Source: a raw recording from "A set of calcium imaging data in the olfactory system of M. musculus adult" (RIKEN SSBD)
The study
The authors use in vivo two-photon GCaMP imaging in adult mice to record sensory neurons, their axon terminals in olfactory bulb glomeruli, and mitral/tufted cells, comparing activity during nasal airflow and during odors.

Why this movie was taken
It is one of a series of repeated trials at airflow rates including 50, 200 and 300 (probably mL/min); this is rate 50, field anterior1, trial 1. It shows olfactory sensory neuron axon terminals in glomeruli; the GCaMP variant is not recorded. Both panels show the same 509 x 509 µm field. Left: fluorescence (gray, fixed contrast, lightly smoothed). Right: dF/F against the mean of 0-9 s (black no change; red +12%, yellow +32%, white +60% or more; blue -10%, cyan -20%), blurred by 4 µm, detector offset not subtracted. 104 frames, 0.429 s apart, 0.0 to 44.2 s, each a 3-frame running mean. Stimulus times are not recorded; onset near 13 s is inferred from other sampled trials of the series. Motion and bleaching are uncorrected, and sniffs cannot be resolved; fast flicker or banding may be aliasing.

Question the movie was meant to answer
Does calcium in these axon terminals change with nasal airflow at this rate, and if so where and when?

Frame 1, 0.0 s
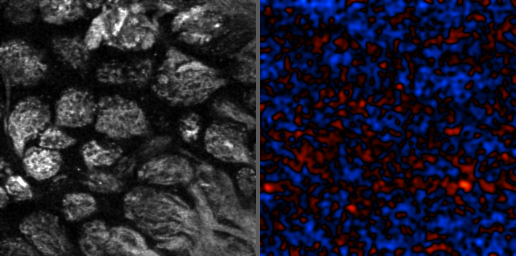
The axons of olfactory sensory neurons converge here into glomeruli, the neuropil balls where they synapse onto mitral, tufted and periglomerular cells. From other work, each glomerulus collects axons from neurons expressing one odorant receptor, so neighbours can respond independently. Spikes from the nose open presynaptic calcium channels, and the calcium that enters drives glutamate release and raises GCaMP fluorescence; feedback inhibition from local interneurons can limit this entry.

GCaMP fills roughly two dozen glomeruli, tens of micrometres to about 100 µm across, and their speckled texture fits densely packed axon branches and terminals. Streaming fibres beside and entering some glomeruli are probably olfactory nerve bundles. The dark gaps would hold unlabelled juxtaglomerular cells, dendrites and vessels. Resting brightness differs among glomeruli, but expression, depth and axon density could cause that as easily as resting calcium.

The trial asks whether airflow alone excites these axons. Sensory neurons can respond to mechanical force as well as odor, though trace odor in the air could mimic that.

At present the terminals are in their pre-stimulus state: dF/F is a fine mosaic of small rises and falls that mostly ignores glomerular borders, as expected from noise. No glomerulus is convincingly active as a unit, although weak sniff-locked activity could be hidden.

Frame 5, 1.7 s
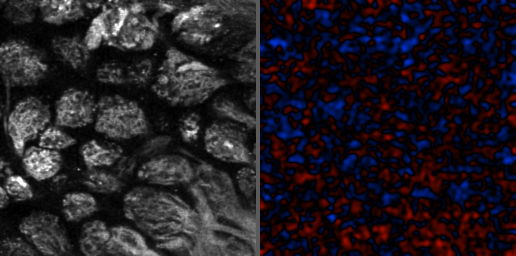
The sensory axons stay at rest, with no glomerulus showing a sustained calcium rise. Average fluorescence drifts from about 1% below baseline toward slightly above it, most clearly across the lower part of the field by 1.7 s. That rise spans several glomeruli, the streaming fibres and the gaps between them. Receptor-driven input should instead pick out individual glomeruli, and the tissue shows no measurable sideways shift, so a field-wide or scan-timed signal fluctuation is more likely than calcium entry.

The one patch near glomerular size overlaps the large, tapered glomerulus that contains a bright curved streak: it sits about 3% low at first and is weakly, patchily raised at 1.7 s. Its terminals could be carrying some spontaneous or sniff-driven firing, which other work finds in resting sensory neurons, but the swing is no larger than the flicker elsewhere. Small patches of resting terminals therefore vary by several percent without a known stimulus, although whole glomeruli vary by only about 1-2%, and an airflow response would have to exceed that and follow glomerular borders.

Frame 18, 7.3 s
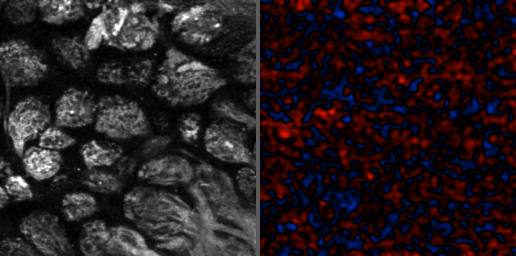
The sensory axon terminals remain essentially at rest through 7.3 s, still before the inferred airflow onset. The weak rise in the tapered glomerulus with the curved streak is present at 2.6 s but gone by about 4 s, so it was a passing fluctuation rather than sustained input.

The best candidate for real activity is a pair of neighbouring glomeruli, a drop-shaped one and the rounder one beside it. Patches inside them rise from about 5.6 to 6.4 s and reach roughly 10-15% in small spots at 7.3 s, but each glomerulus as a whole averages only 1-2%. Spontaneous or breathing-driven spikes could admit a little calcium into some of their terminals. However, neither glomerulus fills as a unit, and at 6.4 s the rise forms a sideways band crossing the gap between them. That favours a scan-timed signal fluctuation, since the tissue shows no measurable sideways shift. The mild net rise at 7.3 s also includes gaps, so it is not evidence of receptor-specific drive.

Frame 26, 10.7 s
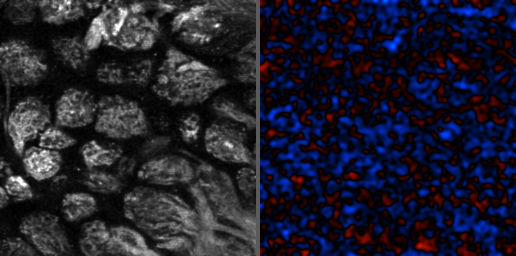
The sensory axon terminals show no sustained calcium entry, and the net drift reverses from a mild rise to about 1% below baseline. The patch in the drop-shaped glomerulus is still raised at 7.7 s but fades by about 9 s, and the round neighbour never joins it as a unit. A brief burst of spontaneous or breathing-driven spikes, followed by calcium clearance, could produce this, but it is only weakly supported. The tapered glomerulus also brightens patchily at 7.7 s; remnants near its streak and outer edge last to about 9.4 s, then vanish.

The decline appears in the lower field by 8.6 s and reaches the upper field by 9.4-10.3 s, crossing glomeruli, nerve bundles and gaps alike. Reduced tonic firing should follow the terminals, so blood-related absorption or signal drift is more likely. Bleaching alone fits poorly, because brightness rose beforehand. With airflow onset inferred near 13 s, any response will start from this slightly lowered level.

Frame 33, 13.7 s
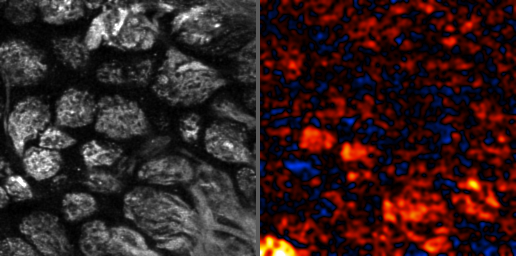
The sensory axons now respond, and calcium rises in selected glomeruli close to the inferred airflow onset. Through 12.9 s the earlier field-wide dip recovers without following glomerular borders. At 13.3 s the glomerulus at the lower corner, beside the nerve-fibre-free side of the field, lights up first at about 12% on average; the small bright oval at the lower edge of the large striated glomerulus follows at about 8%, and the striated one rises faintly. By 13.7 s the corner glomerulus averages about 30%, with spots near 60%. The striated glomerulus, a small wedge-shaped one and an angular one near it average about 10%, and patches in the fibre-rich region reach 20% or more.

Spikes arriving from the nose probably opened presynaptic calcium channels. The match to glomerular outlines, with many neighbours near baseline, argues against drift or movement and fits receptor-specific input. In other work, artificial airflow drives sensory axons in about half of glomeruli, with amplitudes that differ among them [PMC13116878]. Airflow force or trace odor could both supply the input here. Apparent order may reflect drive strength, and averaging blurs true onset by about one frame.

A bright round glomerulus beside the wedge-shaped one dips patchily, perhaps through reduced tonic input or presynaptic inhibition, but this is still weak.

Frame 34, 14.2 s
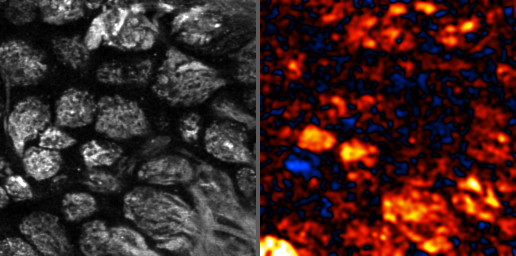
The airflow-linked input is strengthening and recruiting more glomeruli, so sensory terminals are still gaining calcium faster than they clear it. The corner glomerulus now averages about 46%, with about a quarter of it at or beyond the 60% display limit. The wedge-shaped and angular glomeruli average about 19%, reaching 25-30% in their brightest parts, and the striated one fills to about 10-25% across most of its outline. Weaker, patchy rises join in the bright lobed glomerulus at the top, its bright-spotted neighbour and the lateral glomerulus with a bright core, perhaps because their axons receive weaker drive.

In the fibre-rich region, elongated patches exceed 30%. Spikes in axon bundles or obliquely cut terminal zones could each do this.

The tapered, drop-shaped and central glomeruli stay near baseline, so the drive remains selective. The round glomerulus beside the wedge has dipped further, to about -10% in its deepest part but only about -4% on average. This makes reduced tonic firing or presynaptic inhibition more plausible, although the running average makes neighbouring frames partly share data.

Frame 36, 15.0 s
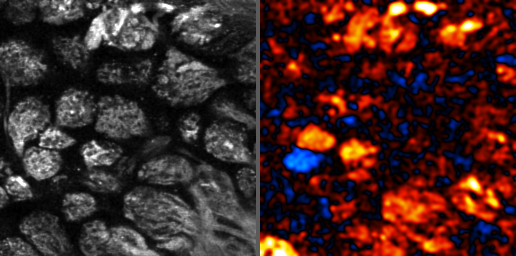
The airflow-linked response is splitting in time: early glomeruli stop gaining calcium while others are still climbing. The wedge-shaped and angular glomeruli peak near 14.6 s, averaging about 25% with brighter parts at 35-40%, then ease to about 20% by 15.0 s. The striated glomerulus weakens modestly and the corner one loses about a quarter of its peak. Clearance is probably catching up with calcium entry as receptors adapt or presynaptic inhibition builds, though one averaged frame cannot establish a decline.

The main lobe of the bright lobed glomerulus and its bright-spotted neighbour keep rising, and two small cropped structures beside them reach about 60%. Their axons may receive slower or later drive.

The round glomerulus beside the wedge now averages about -12% across nearly its whole outline. Its gradual deepening next to an excited neighbour strengthens the case for lost tonic input, by receptor inhibition, airflow clearing an ambient odor, or GABA-mediated presynaptic inhibition. Another round glomerulus shows only a raised arc, with a small dip at its opposite edge. The tissue's sideways shift is far too small to produce the arc, so only part of that glomerulus's axons may be active.

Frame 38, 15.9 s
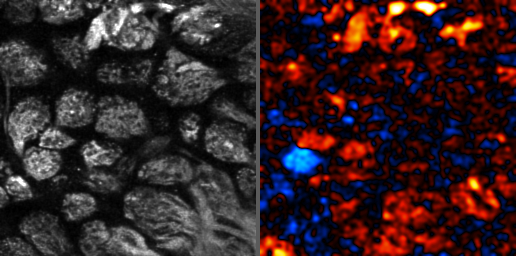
The early-responding sensory axons are now losing calcium quickly, so the decline suspected at 15.0 s is real. The wedge-shaped and angular glomeruli fall from roughly 20% to 8-10% on average in 0.9 s. The corner and striated glomeruli also fade steadily. Spike input to these terminals has probably dropped sharply, leaving pumps and exchangers to clear calcium. Receptor adaptation, presynaptic inhibition or a brief airflow pulse could each explain this, since the stimulus end is unknown.

The decline is uneven: the cropped structures at the top stay at about 50-60%, and parts of the bright-spotted glomerulus and fibre-rich region keep much of their signal. Their axons may still be firing, or may clear larger calcium loads more slowly.

The round glomerulus beside the wedge deepens to about -15%, with a core near -18%, as its neighbour's excitation fades. Loss of its own tonic drive fits well, though slow GABA-B inhibition could also outlast that excitation. Weaker dips of 2-4% begin in two glomeruli below it, one small and bright, one large, dim and oval. Tissue outside the responding glomeruli is not falling, so their axons may be starting to lose tonic input too.

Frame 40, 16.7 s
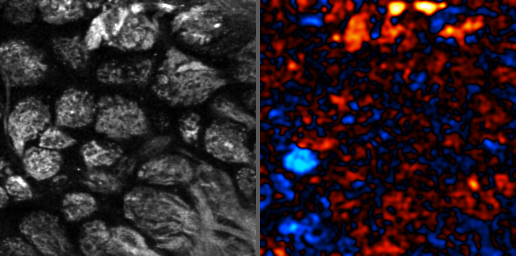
Most early-excited terminals are nearly back to rest, so spike input to them has probably stayed low while calcium is cleared. The angular glomerulus sinks into the noise by 16.7 s, the wedge-shaped one keeps about 4%, the striated one is faint and patchy, and the corner glomerulus keeps only a remnant. The fibre-rich region shrinks to one main spot.

Calcium persists at the top: the cropped structures stay at roughly 50-60% and the bright-spotted glomerulus keeps patches of roughly 20-25%. The lobed glomerulus now divides, its brightest lobe averaging about 17% while the other fades to about 8%; these may be two glomeruli with different receptors.

The round glomerulus is at its lowest, about -16% on average and near -20% at its core. A dip also gathers within the large dim oval glomerulus nearer the corner, about -5% on average and deeper in patches, and in the small bright glomerulus. The surrounding tissue stays at baseline, so their axons have probably lost tonic input too. The small oval at the striated glomerulus's lower edge has swung from excitation to slightly below rest, the first sign here that excitation can be followed by suppression.

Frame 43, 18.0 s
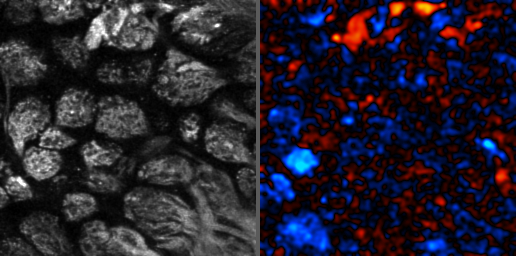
The response is shifting from excitation to lasting suppression in a few glomeruli. Most excited sensory terminals have cleared their calcium: the wedge-shaped glomerulus keeps only a faint trace, the corner and striated ones show no clear response, and the fibre-rich spot disappears. The cropped structures at the top have eased to roughly 25%, and the bright-spotted glomerulus fades too. The brightest lobe of its lobed neighbour holds near 15%, so its axons may still receive some drive.

The round glomerulus stays near -15%, deeper at its core, and the large dim oval one and the small bright one below the round one each average about -8% within their outlines. Their axons have probably lost tonic spikes, through receptor inhibition or ambient odor washout, or undergo slow presynaptic inhibition.

Two smaller sites that were excited earlier are now suppressed: the bright core of the lateral glomerulus falls to -20% or below, and the small oval at the striated glomerulus's lower edge to about -9%. These axons may stop firing after their burst, or receptor adaptation may have cut a tonic drive they had before. A patchy dip in the drop-shaped glomerulus remains ambiguous.

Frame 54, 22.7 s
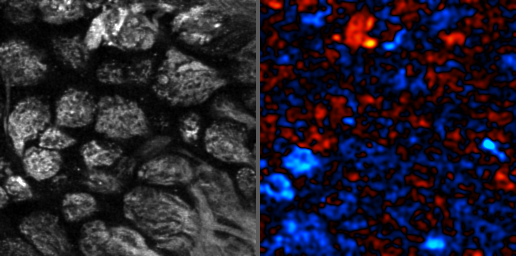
The glomeruli are settling into a state where excitation is nearly over but suppression persists. The cropped structures at the top finish clearing their calcium, fading into the noise by about 20.6 s, so their late input has probably ended. The wedge-shaped glomerulus keeps only a patchy trace.

The round glomerulus eases slightly but still averages about -13%, with a core near -17%, and the dim oval one stays about 7% low. The small bright glomerulus deepens to about -11% as a ring with a spared centre, perhaps because its axons are unevenly affected. Suppression lasting roughly eight seconds, well beyond the neighbours' excitation, favours a sustained loss of tonic sensory drive over the brief GABA-B inhibition known from other work. Whether airflow continues is unknown.

The lateral glomerulus's bright core stays at -20% or below, and the small oval at the striated one's lower edge deepens to about -16%. Both were excited first, so their axons seem to pass from excitation into suppression.

The main lobe at the top stays about 11% raised, which could reflect continuing drive. Two small spots on its border and a patch in the bright-spotted glomerulus, which had returned to rest after the onset burst, rise again to about 15-30%. The tissue's sideways shift is far too small to make these spots, so renewed firing in some axons is possible, though a small depth change is not excluded.

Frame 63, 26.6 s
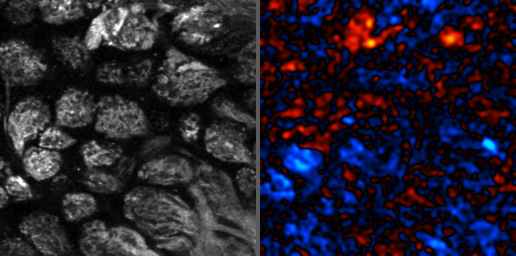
The suppressed glomeruli have begun a slow, incomplete recovery, so tonic calcium entry is probably returning to their axons. The dim oval one breaks into weak patches averaging -4% by 26.6 s, and the small bright one pales to about -8% while keeping its ring. The round one eases only from about -13% to about -10%. Sensory drive could be recovering at different rates, or presynaptic inhibition could be lifting. The lateral glomerulus's bright core stays near the display floor, while the small oval by the striated one recovers from about -16% to -10%.

The wedge-shaped glomerulus holds at only about 4%, strongest along its edge facing the round one, so renewed firing there is not shown. The angular glomerulus shows a weak dip of about 6% across much of its outline, perhaps mild suppression after its excitation.

At the top, the main lobe stays about 10% raised, and a compact patch in the bright-spotted glomerulus climbs gradually to about 24%. Because only part of that glomerulus brightens, a subset of its axons may be gaining drive, though a small depth change could also contribute.

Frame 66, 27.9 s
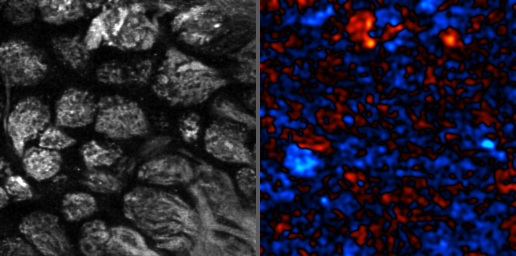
The suppressed glomeruli are separating: two recover while one stays inhibited. The small bright glomerulus loses its ring and keeps only weak patches by 27.9 s, and the dim oval one sinks into the noise, so tonic calcium entry has probably largely returned to their axons. The round glomerulus stays filled at about -11%, with a core near -16%, so its easing has paused. Different rates fit receptor-specific loss of drive better than one shared inhibitory signal, though locally differing presynaptic inhibition remains possible.

The angular glomerulus's dip fades to about -4% and merges with weak lowering across nearby gaps, which weakens the case for suppression after its excitation. The wedge-shaped glomerulus stays a few percent raised, mainly along the edge facing the round one, so renewed firing is still unproven. At the top, the main lobe's interior falls from about 10% to 6%, so its remaining drive may be waning, while the border spots and compact patch hold.

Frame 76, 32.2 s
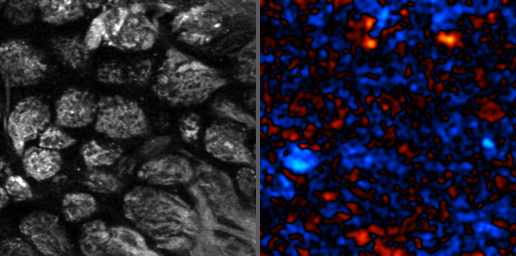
Suppression now outlasts nearly all the excitation: the round glomerulus stays filled at about -12%, with a core near -17%, through 32.2 s, roughly 18 s after its dip began. Its axons probably still lack tonic sensory drive, although sustained presynaptic inhibition or a persistent focus change could contribute. The small bright glomerulus keeps a weak, partial dip of about 5%, so its recovery is incomplete. The dim oval one stays in the noise, and the small oval by the striated one is back near rest. The lateral glomerulus's bright core is still lowered but recovering.

The wedge-shaped glomerulus loses most of its raised edge by about 30.9 s, leaving no sign of renewed firing. At the top, the main lobe's interior fades gradually to about 3%, consistent with calcium clearance as drive wanes. Two spots remain along its border, and the bright-spotted glomerulus keeps its compact patch, all near 20-25%. They are too strong for the tissue's tiny sideways shift, so local axon activity or a small depth change must be considered.

A fibrous structure beside the lateral glomerulus looks faintly raised in patches from roughly 30 s, but it averages only about 2%, within its earlier variation, so it does not show late input.

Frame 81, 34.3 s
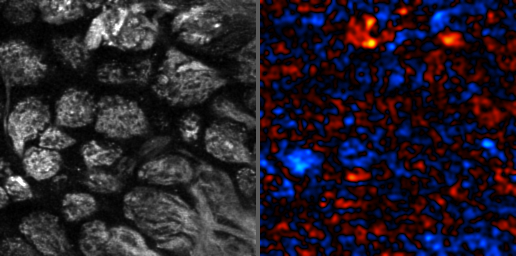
Sensory input to the main lobe at the top may be renewing: its interior climbs from about 3% at 32-33 s to roughly 8-9% by 34.3 s. This weakens my 32.2 s reading of gradual calcium clearance. Its axons may fire intermittently, but the hot spots along its border are unchanged in place, so a focus shift through the lobe could also contribute. The compact patch in the bright-spotted glomerulus holds steady.

The round glomerulus averages about -10%, still filled with a core near -15%, about 20 s after its dip began, so its tonic drive has probably not fully returned. The small bright glomerulus keeps only a weak, partial dip. The angular one fills more of its outline at about -5%, so mild suppression after excitation remains possible. A raised strip just below it, at the upper edge of the next glomerulus, averages about 6%. That is more than the measured sideways shift can explain, but the glomerulus as a whole rises only about 2%, so the strip does not show unified input.

The fibrous structure stays patchy and merges with surrounding weak increases, so it still gives no sign of late input.

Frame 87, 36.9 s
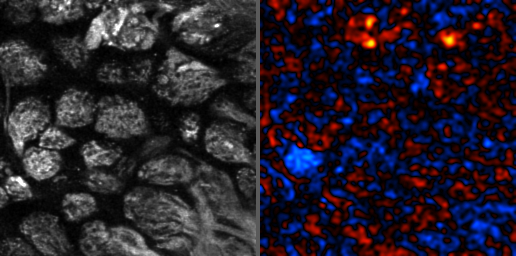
The excitation at the top is not renewing. The main lobe's interior thins from about 35.2 s and is only 3-5% raised by 36.5 s, while the two hot spots on its border stay fixed near 25-30%. That corrects my 34.3 s suggestion of returning input: the refill was a brief fluctuation. The fixed spots belong to small parts of the lobe, perhaps a few axon branches that stay active, although a small depth change could do the same. The compact patch in the bright-spotted glomerulus strengthens a little without spreading, so it is equally ambiguous.

The round glomerulus is now the clearest persistent response that fills a whole glomerulus. It averages about -11% and fills its outline evenly at 36.9 s, about 23 s after its dip began, so its axons probably still lack tonic spikes, although sustained presynaptic inhibition remains possible. The lateral glomerulus's bright core has recovered to about -4% on average, with patches still lower.

The angular glomerulus's dip and the raised strip below it fade together by about 36.5-36.9 s, which shows how weak both are. The tapered glomerulus shows a dip of about 3% at its edge beside weak internal rises, no larger than its earlier fluctuations.

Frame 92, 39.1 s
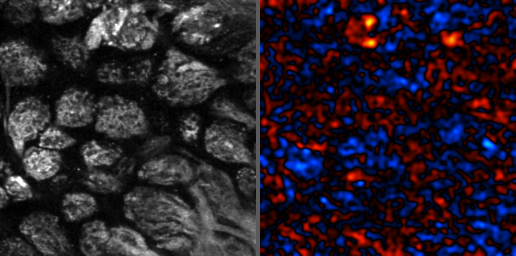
The round glomerulus is still suppressed, but its dip weakens from an evenly filled -11% at 36.9 s to a patchier -6% by 39.1 s, about 25 s after it began. Tonic spikes may be starting to return to its axons. The same glomerulus has paused before in its recovery, so this needs to last.

A thin raised rim of about 10% sharpens at 38.6-39.1 s where the wedge-shaped glomerulus meets the round one. The angular glomerulus's weak dip persists and the strip below it is raised by about 5%. The measured sideways shift predicts only about 1% at such edges, so it does not explain the rim or strip, but neither fills a glomerulus and neither shows renewed input. Tissue outside the responding glomeruli stays at baseline, so background is not causing the round one's weakening.

The small, isolated bright glomerulus beside the lateral one dips about 5%, perhaps mild loss of drive. The lateral one's bright core remains partly lowered. The fixed spots at the top persist without spreading, so no new sensory input is evident there.

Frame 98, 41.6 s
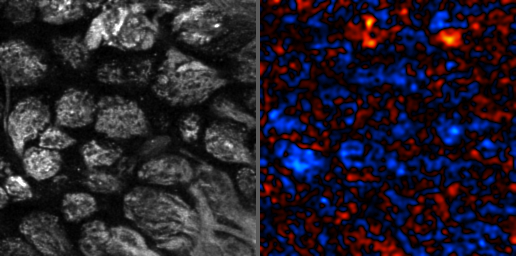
The round glomerulus is still suppressed, and its dip deepens again to about -10% on average, with a core near -14%, by 41.2-41.6 s, roughly 27 s after it began. The thinning at 39.1 s was therefore partly a fluctuation, although the dip is now shallower than its early -16%. Its axons probably still lack some tonic drive. A lowering of only about 1% in tissue along the same row adds little, and the rim along the wedge-shaped glomerulus stays weakly raised.

The angular glomerulus again sits about 5% low as the raised spot below it fades at 40.3 s, so the two do not always move together and late mild suppression remains possible. A new strip of about 3% below it at 41.6 s is within the noise. The small isolated glomerulus stays about 5% low, while the drop-shaped one lowers by only about 3%, briefly and in part; neither is secure.

At the top, the main lobe's interior stays weak and patchy while the bright-spotted glomerulus keeps its compact patch, giving no sign of renewed input.

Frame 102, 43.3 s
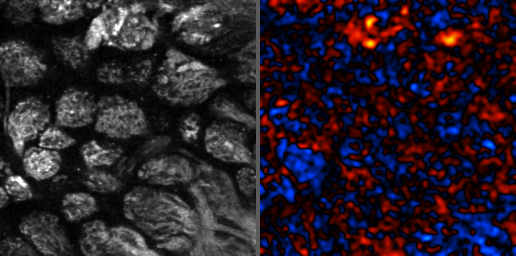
The round glomerulus is still weakly suppressed near the end of the recording, roughly 29 s after its dip began. Its dip eases from about -10% to about -6% by 43.3 s and is now patchy rather than filled, so its axons may be regaining some of their tonic spikes. Tissue along the same row rises by only about 1% at the same time, so background accounts for a minor part of the easing. A sustained presynaptic brake or focus change remains possible. The small bright glomerulus below it keeps a weak, partial dip of about 4%.

The angular glomerulus thins to a patchy ring averaging about -2%, while the rise below spreads from a strip into an arc over the upper part of the next glomerulus, which averages about 3%. Weak firing there is possible, but the change is barely above earlier fluctuations.

At the top, the main lobe's interior partly refills to about 9%, while its border spots stay fixed. It has refilled and faded before, so renewed sensory input is unproven.

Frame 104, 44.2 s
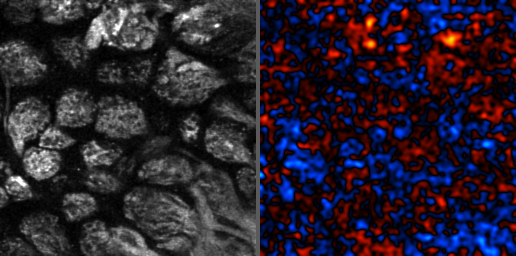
The round glomerulus ends the recording still partly suppressed, about 30 s after its dip began. By 44.2 s its dip is patchy and averages about -6%, roughly a third of its depth at 16.7 s, so tonic calcium entry has probably recovered partly, though unevenly. The drop-shaped glomerulus above it lowers in its lower half only at 44.2 s, too briefly and partially to show lost drive. The main lobe's interior thins again while its border spots stay fixed, so its latest refill was another fluctuation. The rise below the angular glomerulus also breaks up, which argues against late firing there.

In this trial, calcium in these axon terminals does change close to the inferred airflow onset. A subset of glomeruli is excited from about 13.3 s and mostly clears within several seconds, some later at the top, while a few others are suppressed for longer. Two small sites, the lateral glomerulus's core and the oval below the striated one, are excited first and suppressed afterward. This selectivity fits receptor-specific input, but one trial cannot separate airflow force from trace odor, or lost sensory drive from presynaptic inhibition.

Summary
Olfactory sensory neurons send axons into glomeruli, where spikes open presynaptic calcium channels and drive glutamate release; GCaMP reports that calcium. From other work, each glomerulus serves one odorant receptor, so neighbours can respond independently.

Until about 12.9 s the terminals showed only weak fluctuations that mostly ignored glomerular borders. From 13.3 s the corner glomerulus gained calcium first, followed by the striated, wedge-shaped and angular glomeruli, with weaker recruitment at the top by 14.2 s. The corner glomerulus averaged about 45% at its peak; the wedge-shaped and angular ones peaked near 14.6 s at about 25% on average, and most early responders had largely cleared by 16.7-18.0 s. The cropped structures at the top stayed near 50-60% until about 16.7 s and faded by 20.6 s.

Meanwhile the round glomerulus beside the wedge fell to about -16% (core near -20%), then recovered slowly to about -6% at 44.2 s. The dim oval one dipped and recovered by about 27.9 s; the small bright one recovered more slowly. The lateral glomerulus's bright core and a small oval below the striated glomerulus were excited first and suppressed afterward. Lost tonic drive or presynaptic inhibition could explain these dips.

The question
The movie answers this largely. Calcium changes clearly, close to the inferred airflow onset: at 14.2 s selected glomeruli are raised within their outlines while others stay near baseline, unlike the mosaic at 0.0 s. Excitation is mostly brief; suppression is clear at 22.7 s and outlasts it. The three other trials examined at this rate repeat the same map of early excitation and suppression, with corner half-rise times of 13.4-13.5 s, so the response is repeatable and not a chance movement.

The cause is less secure. Stimulus times are unrecorded, and trace odor could produce the same selectivity as mechanical force, although other work finds airflow responses in about half of glomeruli [PMC13116878]. In two trials at rate 200, the corner glomerulus stays excited until about 23 s before falling. If stimulus timing is the same at both rates, the decline near 15 s here reflects weaker sustained drive, adaptation or inhibition rather than the stimulus ending. The late spots at the top are too strong for the tissue's sideways shift, about 0.3 µm or less; local axon activity or a depth change could cause them. The weak late changes around the angular glomerulus do not repeat.

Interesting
1. The round glomerulus is suppressed for about 30 s, beginning as its wedge-shaped neighbour is excited but far outlasting that excitation, and it recovers only gradually. Its axons may lose tonic firing, or local interneurons may inhibit their terminals. I am confident of the dip, which recurs in every trial examined, but not of its cause. GABA-B blockade and imaging of the same receptor's neurons in the nose would separate these.

2. Excited glomeruli differ in timing: the wedge-shaped and angular ones peak near 14.6 s and halve by about 15.6 s, while the cropped structures at the top halve only at about 17.8 s. Receptor adaptation, airflow reaching different nasal regions, or calcium load could differ. I am fairly confident, because the order repeats. Faster imaging with recorded airflow and respiration, at several rates, would test this.

3. Some terminals change sign. The small oval below the striated glomerulus goes from about 19% above rest to about 16% below it by 22.7 s, and the lateral glomerulus's bright core also crosses from excitation to suppression. Sensory neurons may pause after a burst, or interneurons may inhibit their terminals. At rate 200 the oval's dip deepens only after the corner's excitation ends near 24 s, which favours a pause once drive falls. I am moderately confident. Varying airflow duration would test this.

